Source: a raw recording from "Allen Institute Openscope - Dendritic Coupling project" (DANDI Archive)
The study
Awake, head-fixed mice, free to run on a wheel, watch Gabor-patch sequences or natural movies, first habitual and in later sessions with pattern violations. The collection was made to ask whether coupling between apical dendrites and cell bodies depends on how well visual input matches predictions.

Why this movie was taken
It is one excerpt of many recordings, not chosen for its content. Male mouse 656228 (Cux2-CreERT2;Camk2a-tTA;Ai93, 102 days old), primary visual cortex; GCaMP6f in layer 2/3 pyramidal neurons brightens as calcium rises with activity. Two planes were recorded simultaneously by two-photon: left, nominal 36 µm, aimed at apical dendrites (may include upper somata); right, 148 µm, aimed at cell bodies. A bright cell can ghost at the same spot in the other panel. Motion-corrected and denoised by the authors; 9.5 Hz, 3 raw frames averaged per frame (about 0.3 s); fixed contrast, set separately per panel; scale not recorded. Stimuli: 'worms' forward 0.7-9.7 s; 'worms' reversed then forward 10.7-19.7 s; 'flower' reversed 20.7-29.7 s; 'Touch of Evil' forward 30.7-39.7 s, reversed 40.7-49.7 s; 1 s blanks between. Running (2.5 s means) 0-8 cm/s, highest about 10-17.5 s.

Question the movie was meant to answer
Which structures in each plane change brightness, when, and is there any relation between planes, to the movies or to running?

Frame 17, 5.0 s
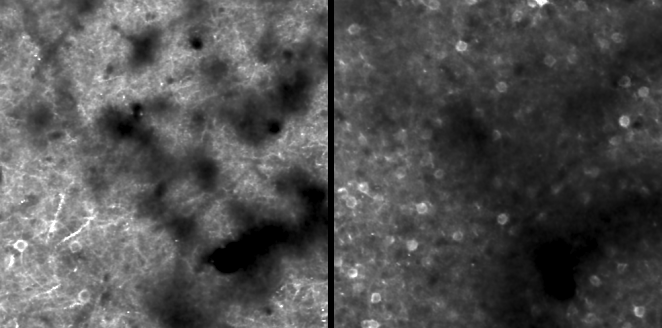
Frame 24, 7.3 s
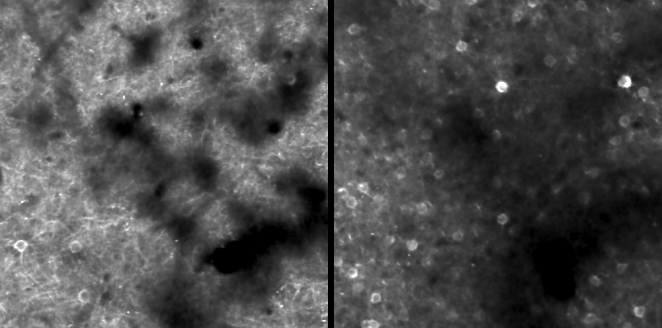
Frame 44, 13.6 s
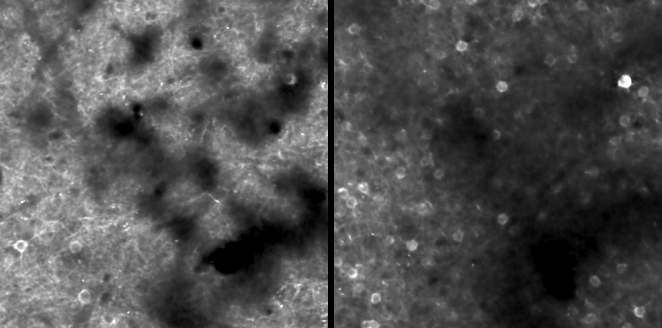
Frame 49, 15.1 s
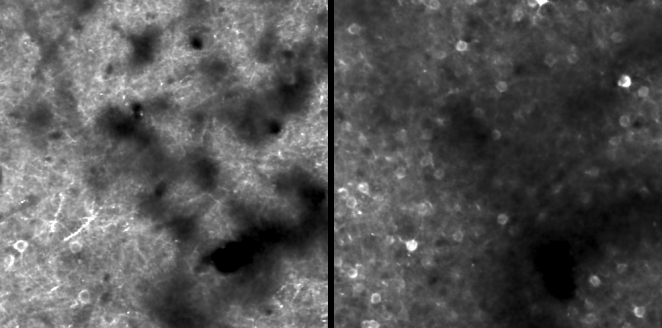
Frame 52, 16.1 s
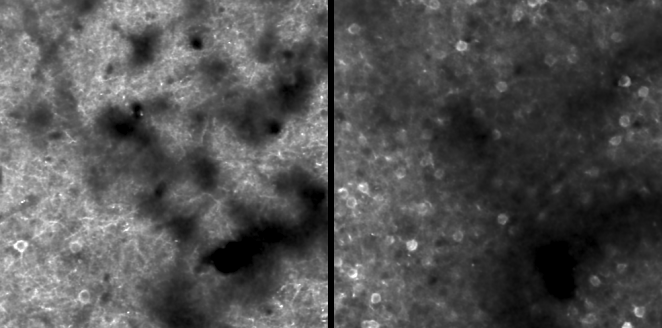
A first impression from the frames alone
One superficial tuft fires about 4.3-4.4 s after clip onset in four of five clips. Seen: the same branches and edge structure flare at 5.0, 15.1, 35.0 and, more weakly, 45.1 s. Subtracting the stated clip onsets (0.7, 10.7, 30.7, 40.7 s) gives 4.3, 4.4, 4.3 and 4.4 s. The far-edge deep soma joins at three of these times. The notes treated these as separate events and did not report the common latency. Inference: the tuft may be tied to elapsed time or to mid-clip content. Near the midpoint of a 9 s clip, forward and simple reversed play show nearly the same image at the same latency, so 35.0 and 45.1 s could share content. That cannot by itself explain a match between 'worms' and 'Touch of Evil'. The pattern was found afterwards, the last event is faint, and no flare was noted near 25.0 s in 'flower'.

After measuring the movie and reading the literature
A superficial dendrite group flares mid-clip, not always
In a mouse's visual cortex, one group of fine surface branches lit up about 4.3 seconds into four of five movie clips, but also once near the start of the fifth; cells in two of four other movie-viewing recordings likewise kept their timing across differently named clips, so shared or mislabelled film content is more likely than an internal clock.

First, what could not be tested: the films, presentation log and full session were unavailable, so the cause is untested. And this movie's whole population does not show latency locking above chance (P = 0.10).

What is seen: a set of fine branches in the shallow plane, with an elongated profile at the field edge and several short segments, brightens together 4.3-4.4 s after onset in four of five clips (5.0, 15.1, 35.0, 45.1 s). The image is stable to 0.05 px, and six segment traces correlate at 0.79-0.94. These are most simply calcium transients.

The first account was incomplete. A fifth event at 21.4 s, 0.7 s after 'flower' onset, is as strong as the counted one at 45.1 s (z 6.4 against 6.9). At 45 s the two main branches peak about 0.6 s apart. So this may be one tuft with unequal branches or two cells; I cannot separate them. The deep edge soma joins three of four mid-clip events and fires at other times.

Is the latency more than chance? With a mask drawn from the events, correction over this movie's structures gives P = 0.003-0.032. With the automatic structure, which finds only three events, it gives 0.20-0.55. The evidence is suggestive.

The other movies add a clue. In a stationary mouse, with fragments merged, 7 of 8, 6 of 7 and 5 of 6 structures keep their latency between three clips labelled 'flower' or 'worms', while the preceding clip matches them in 0 of 4 each time. In the same mouse's forward session, 'Touch of Evil' and the following 'flower' share 3 of 4. Pooled, 11 three-clip clusters against 0.82 expected (P = 0.002); the Gabor control shows none. But this comes from 2 of 5 natural-movie recordings; two have no clusters, and this movie has one, not above chance.

Matching between some clips and not others is what shared content, or wrong labels, predicts; a clock should match all. V1 neurons are known to give sparse, well-timed episodes to a repeated movie (PMC8397750). What would be new is the same timing in different films, if the labels hold. I put content or labels at 45%, chance at 28%, running at 14% (the bins are too coarse) and elapsed time at 10%.

Three-frame averaging limits timing to 0.3 s and cannot create a 10-s recurrence; fine-scale correlation shows no copied frames. Denoising was not checked against raw data. Next: check the film labels in the presentation log, then average this set over all repeats.

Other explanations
1. Chance or selection, about 28%. For: found afterwards; an equally strong 21.4 s event was left out; the automatic structure gives corrected P = 0.20-0.55; the movie as a whole does not pass. Against: latency spread 0.14 s, below one frame; corrected P = 0.003-0.032 with the hand-drawn mask.
2. Running or arousal, about 14%. For: the five rises (4.7, 14.8, about 21.4, 34.7, about 44.8-45.1 s) lie in 2.5-s bins with movement (and the record). Mean brightness is high at 15.1 and 45.1 s. Against: 12 of 20 bins have movement, so 5 of 5 has a chance of about 0.08; correlation with binned tuft peak 0.37, P = 0.105. Locking also appears in a mouse that did not run. 2.5-s means cannot decide.
3. Elapsed time or expectation, about 10%. For: one latency across labels and directions. Against: 'flower' gives its event at 0.7 s; population matching is confined to some pairs.
4. Midpoint content shared by forward and reversed play: a form of the best explanation. It could join 35.0 and 45.1 s; time-reversed population matching in this movie was weak, at most 0.27.
5. Imaging artefact, about 3%. Registered to 0.05 px; no frame copying near 10 s; no matching deep-plane structure at the same place. Averaging three raw frames sets the 0.3 s resolution and may hide differences below that, but cannot make a 10-s recurrence. The authors' denoising may smooth neighbouring frames; untested on raw data. Each panel is a fixed excerpt of 50 s, so five clips are a small and possibly unrepresentative sample.

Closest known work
PMC8397750 (opened, passages), the nearest: mouse V1 L2/3 neurons answer a repeated natural movie with sparse episodes precise in time but variable in gain. Same: sparse, well-timed, gain-variable events. Differs: one identical clip repeated, many trials. Left as new, if labels are right: the same timing in clips with different film names, and in superficial dendrites.
PMC10619982 (opened, passages): 97% of V1 units are movie-tuned, including when immobile, and scrambling frames did not abolish V1 selectivity. Supports content as the driver. Differs: spikes, one movie.
PMC7973048 (opened, passages): V1 cue-evoked persistent or delayed-peak activity; interval timing not found after unrewarded pairing. Bears against a clock here. Differs: conditioning.
PMC6974354 (opened, passages): V1 L5 tuft transients are widespread and highly correlated, about 3% branch-specific; running and visual stimulation raise activity. Same: many segments together. Differs: L5, gratings.
PMC10849505 (not opened; opening of abstract): learned timing in L2/3 V1. A lead only.
PMC10860604, PMC10192216 (opened by keyword): earlier apical/somatic data without these films.

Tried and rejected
Motion as cause (none). Copied frames (none). Same branches on other days (not found; small-shift search). Time-reversed matching (weak). Running correlation (not significant). Parent soma in the deep plane (the edge soma misses 35.0 s and fires at other times). My first cluster null moved each structure independently and was too generous; replaced by a joint shift with fragments merged, which kept the effect in two recordings but not in this movie alone. Not run: averaging over all repeats, raw undenoised data, comparison of film frames, check of the presentation log.

